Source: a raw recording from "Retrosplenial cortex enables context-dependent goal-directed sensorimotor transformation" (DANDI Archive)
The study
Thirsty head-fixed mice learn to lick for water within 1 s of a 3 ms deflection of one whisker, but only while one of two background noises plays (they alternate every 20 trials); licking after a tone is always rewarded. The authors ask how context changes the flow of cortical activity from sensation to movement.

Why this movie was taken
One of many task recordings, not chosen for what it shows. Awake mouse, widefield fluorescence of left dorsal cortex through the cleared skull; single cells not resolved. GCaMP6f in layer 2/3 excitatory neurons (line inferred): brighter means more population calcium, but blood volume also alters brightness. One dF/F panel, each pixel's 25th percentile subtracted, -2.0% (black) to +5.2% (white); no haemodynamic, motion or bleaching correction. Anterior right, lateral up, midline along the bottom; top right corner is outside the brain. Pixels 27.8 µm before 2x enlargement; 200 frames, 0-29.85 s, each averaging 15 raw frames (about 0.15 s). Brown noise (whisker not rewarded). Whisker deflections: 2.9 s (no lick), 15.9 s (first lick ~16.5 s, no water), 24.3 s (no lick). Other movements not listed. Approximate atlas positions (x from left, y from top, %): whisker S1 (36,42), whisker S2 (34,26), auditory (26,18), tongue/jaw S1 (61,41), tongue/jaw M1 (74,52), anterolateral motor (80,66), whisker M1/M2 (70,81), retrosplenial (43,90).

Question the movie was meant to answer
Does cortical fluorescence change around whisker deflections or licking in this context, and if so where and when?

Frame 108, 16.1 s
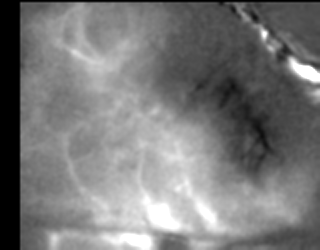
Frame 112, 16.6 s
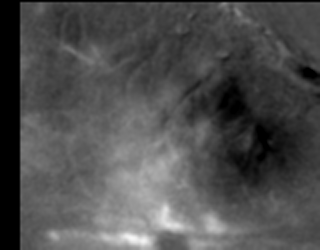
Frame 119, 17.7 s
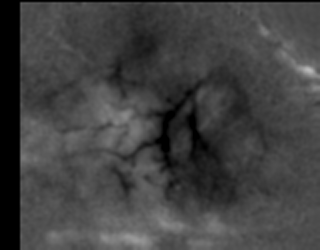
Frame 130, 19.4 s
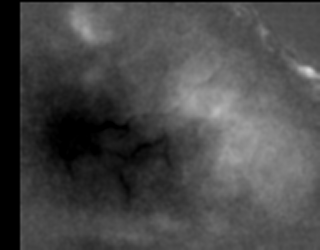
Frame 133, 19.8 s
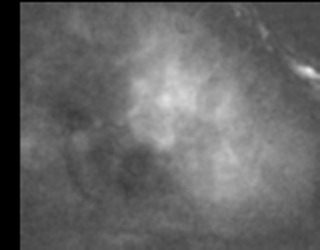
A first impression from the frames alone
Paired sensory and frontal foci slide together during a burst, in opposite directions on two occasions. Seen: from 14.4 to 15.3 s the orofacial sensory focus contracts toward its anterior side and the frontal focus moves anterolaterally. From 19.4 to 19.8 s the sensory focus moves back toward whisker S1 while the frontal focus moves medially toward whisker motor cortex, and the brain edge stays still. Established: mouse S1 and M1 are linked body part by body part with mirrored layouts. Inference: the linked maps may be scanned continuously within one behavioural bout (for example jaw to whisker pad), rather than separate areas simply switching on and off. The notes describe the second shift but do not link it to the opposite one.

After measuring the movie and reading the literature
Sensory and motor bright spots shift together
In two brief bursts in one mouse, bright spots in face-sensation cortex and frontal movement cortex changed place with opposed, mirror-like direction, but the recording cannot settle whether activity slid across the map or neighbouring sites lit up in turn.

What could not be tested comes first: there was no blood correction, face video or frame-rate finer than 0.15 s, so the cause and the switching-versus-sliding question stay open.

Two bright foci, one near tongue/jaw S1 and one in frontal motor cortex, change place in both bursts, with opposed directions (2 of 2 events). A smooth slide is seen in neither. In the first, the sensory peak moves about 0.3 mm in a single frame and then holds; the frontal peak moves about 0.35 mm laterally, mostly one to three frames later, and the burst is two pulses. In the second, a new sensory spot toward whisker S1 rises from about 1 to 5% while the older spot, 0.7 mm away, stays lit. The frontal shift then is weak: its medial direction holds from frame 130 to 133 but not from 129.

The model comparison did not settle it. A sum of two fixed images fits better in 7 of 18 frame-windows, a shifted image in 10, with one tie; frontal event 2 never favours the sum. The shift model has more fitted freedom. My preference for switching (58%) rests mainly on the coexisting sensory spots and the one-frame jump.

The opposed relation extends beyond the two events, weakly. In 5 of 5 GCaMP movies from 4 mice the frame-to-frame shifts have the predicted sign (rho -0.18 to -0.41), 3 of 5 at p < 0.05, and 0 of 1 GFP movie shows it (+0.13). A first tracker gave mixed signs, so this is exploratory. Anterior sensory pixels co-vary with lateral frontal pixels in 5 of 5 GCaMP movies, yet the slope alone is within its null in 2 of 5 and GFP shows a weaker version.

Blood remains a contributor: the second event starts beside a receding vessel-shaped darkening, and the first sensory shift depends on the frame subtracted. Averaging 15 raw frames could turn a fast sweep into a jump. Background subtraction cannot create the time change but alters centroids.

The first reader's mirrored layout is therefore partly supported; continuous scanning is not shown but not excluded (about 20%). Movement as the driver is inference.

The source paper, the nearest opened, reports area-level pre-stimulus seed correlations (Fig. 4, by caption) and trial-averaged propagation; the passages read do not mention opposed displacements. Spontaneous motifs following S1-motor links are established, as is S1-to-M1 topography in rat. What is left as new is modest: opposed displacements within single bursts.

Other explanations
1. Continuous sweep over linked maps (first reader), about 20%. For: opposed signs; 10 of 18 frame-windows fit a shift better, including frontal event 2 in 3 of 4. Against: coexisting sensory spots in event 2, one-frame sensory jump in event 1, sensory and frontal shifts at different times. 0.15 s averaging could hide a fast sweep.
2. Blood darkening or clearing on one flank, about 12% as the main cause, more as a contributor. For: the event 1 sensory shift shrinks when frame 96 is subtracted; a dark patch lies behind that focus; event 2 begins beside a receding vessel-shaped darkening; the GFP movie has a weaker static map after motion masking (correlation -0.51, slope -0.38, peak r 0.30) and a sensory-frontal position correlation of -0.48 before high-pass filtering, -0.17 after. Against: the (169,101) spot gains 2.9 points in one frame, fast for blood (inference); no opposed frame-to-frame shift in GFP.
3. Chance or hand-picked frames, about 8%. For: the event 2 frontal direction depends on the start frame; correlations are weak. Against: same sign in 5 of 5 GCaMP movies.
4. Brain motion, about 2%. Against: steady edge contrast within each event.

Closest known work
Nearest paper opened: PMC13313688 (passages read), the source: same data set; area-level seed correlations between whisker and orofacial sensory and motor areas. Left as new: single-burst opposed displacements, and the within-area anterior-to-lateral pairing.
PMC5328594 (passages read): spontaneous motifs and seed-pixel maps in mouse GCaMP; barrel neurons linked to barrel and motor cortex, attributed to axonal projections, citing Ferezou 2007, Mohajerani 2013, Vanni and Murphy 2014. Same principle; no orofacial opposed displacement in passages read. Mohajerani 2013 itself was not read (the id tried in a check is not in the open collection).
PMC3556600 (passages read): rat S1/S2 whisker projections to M1; anatomy, not activity.
PMC3914153 (passages read): rat S1 whisker and forelimb projections differ in topography.
PMC9905141 (passages read): S1, M1 and S2 axonal links in newborn mouse; nothing on opposed shifts found.
PMC8385384 (passages read): optic-flow maps of widefield activity within sensorimotor cortex in spontaneous movement bouts; no paired opposed shifts in passages read.
PMC13733777 (passages read): stimulus-evoked lateral propagation from wS1; frontal cortex excluded from its propagation analysis.
PMC8285666 and PMC6859494 (abstracts only): whisker-to-lick sequence with orofacial suppression; tongue-jaw M1 versus whisker S1.

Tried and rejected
A first tracker with a loose frontal mask caught the border with the sensory focus. It gave mixed results: rho for sensory dx and frontal dy -0.31, -0.05, -0.48, +0.10, +0.04 in GCaMP raw and +0.17 in GFP, and a GFP position correlation of -0.71. Separated windows replaced it after the result was seen, so the pooled p values are exploratory and uncorrected. In the intermediate windows the same pair was -0.05 to -0.38 raw in GCaMP, -0.04 in GFP; four component pairs were computed.
Seed maps near the sensory-frontal border are confounded by spread, so the map was recomputed on time differences. The GFP map was weak without motion masking (-0.26) and stronger with it (-0.51), so the static map is not claimed to be purely neural.
My earlier statement that the fixed-sum model was the more flexible one was wrong and is withdrawn.
Processing: averaging 15 raw frames can merge a sequence into one image or make a sweep look like a jump. The fixed per-pixel 25th-percentile subtraction cannot create a change over time but does alter centroids. Smoothing and scattered light can broaden correlations. The events were excerpted by eye; pooled tests exclude them.
Ten literature searches found no paper on paired opposed shifts; open papers only.

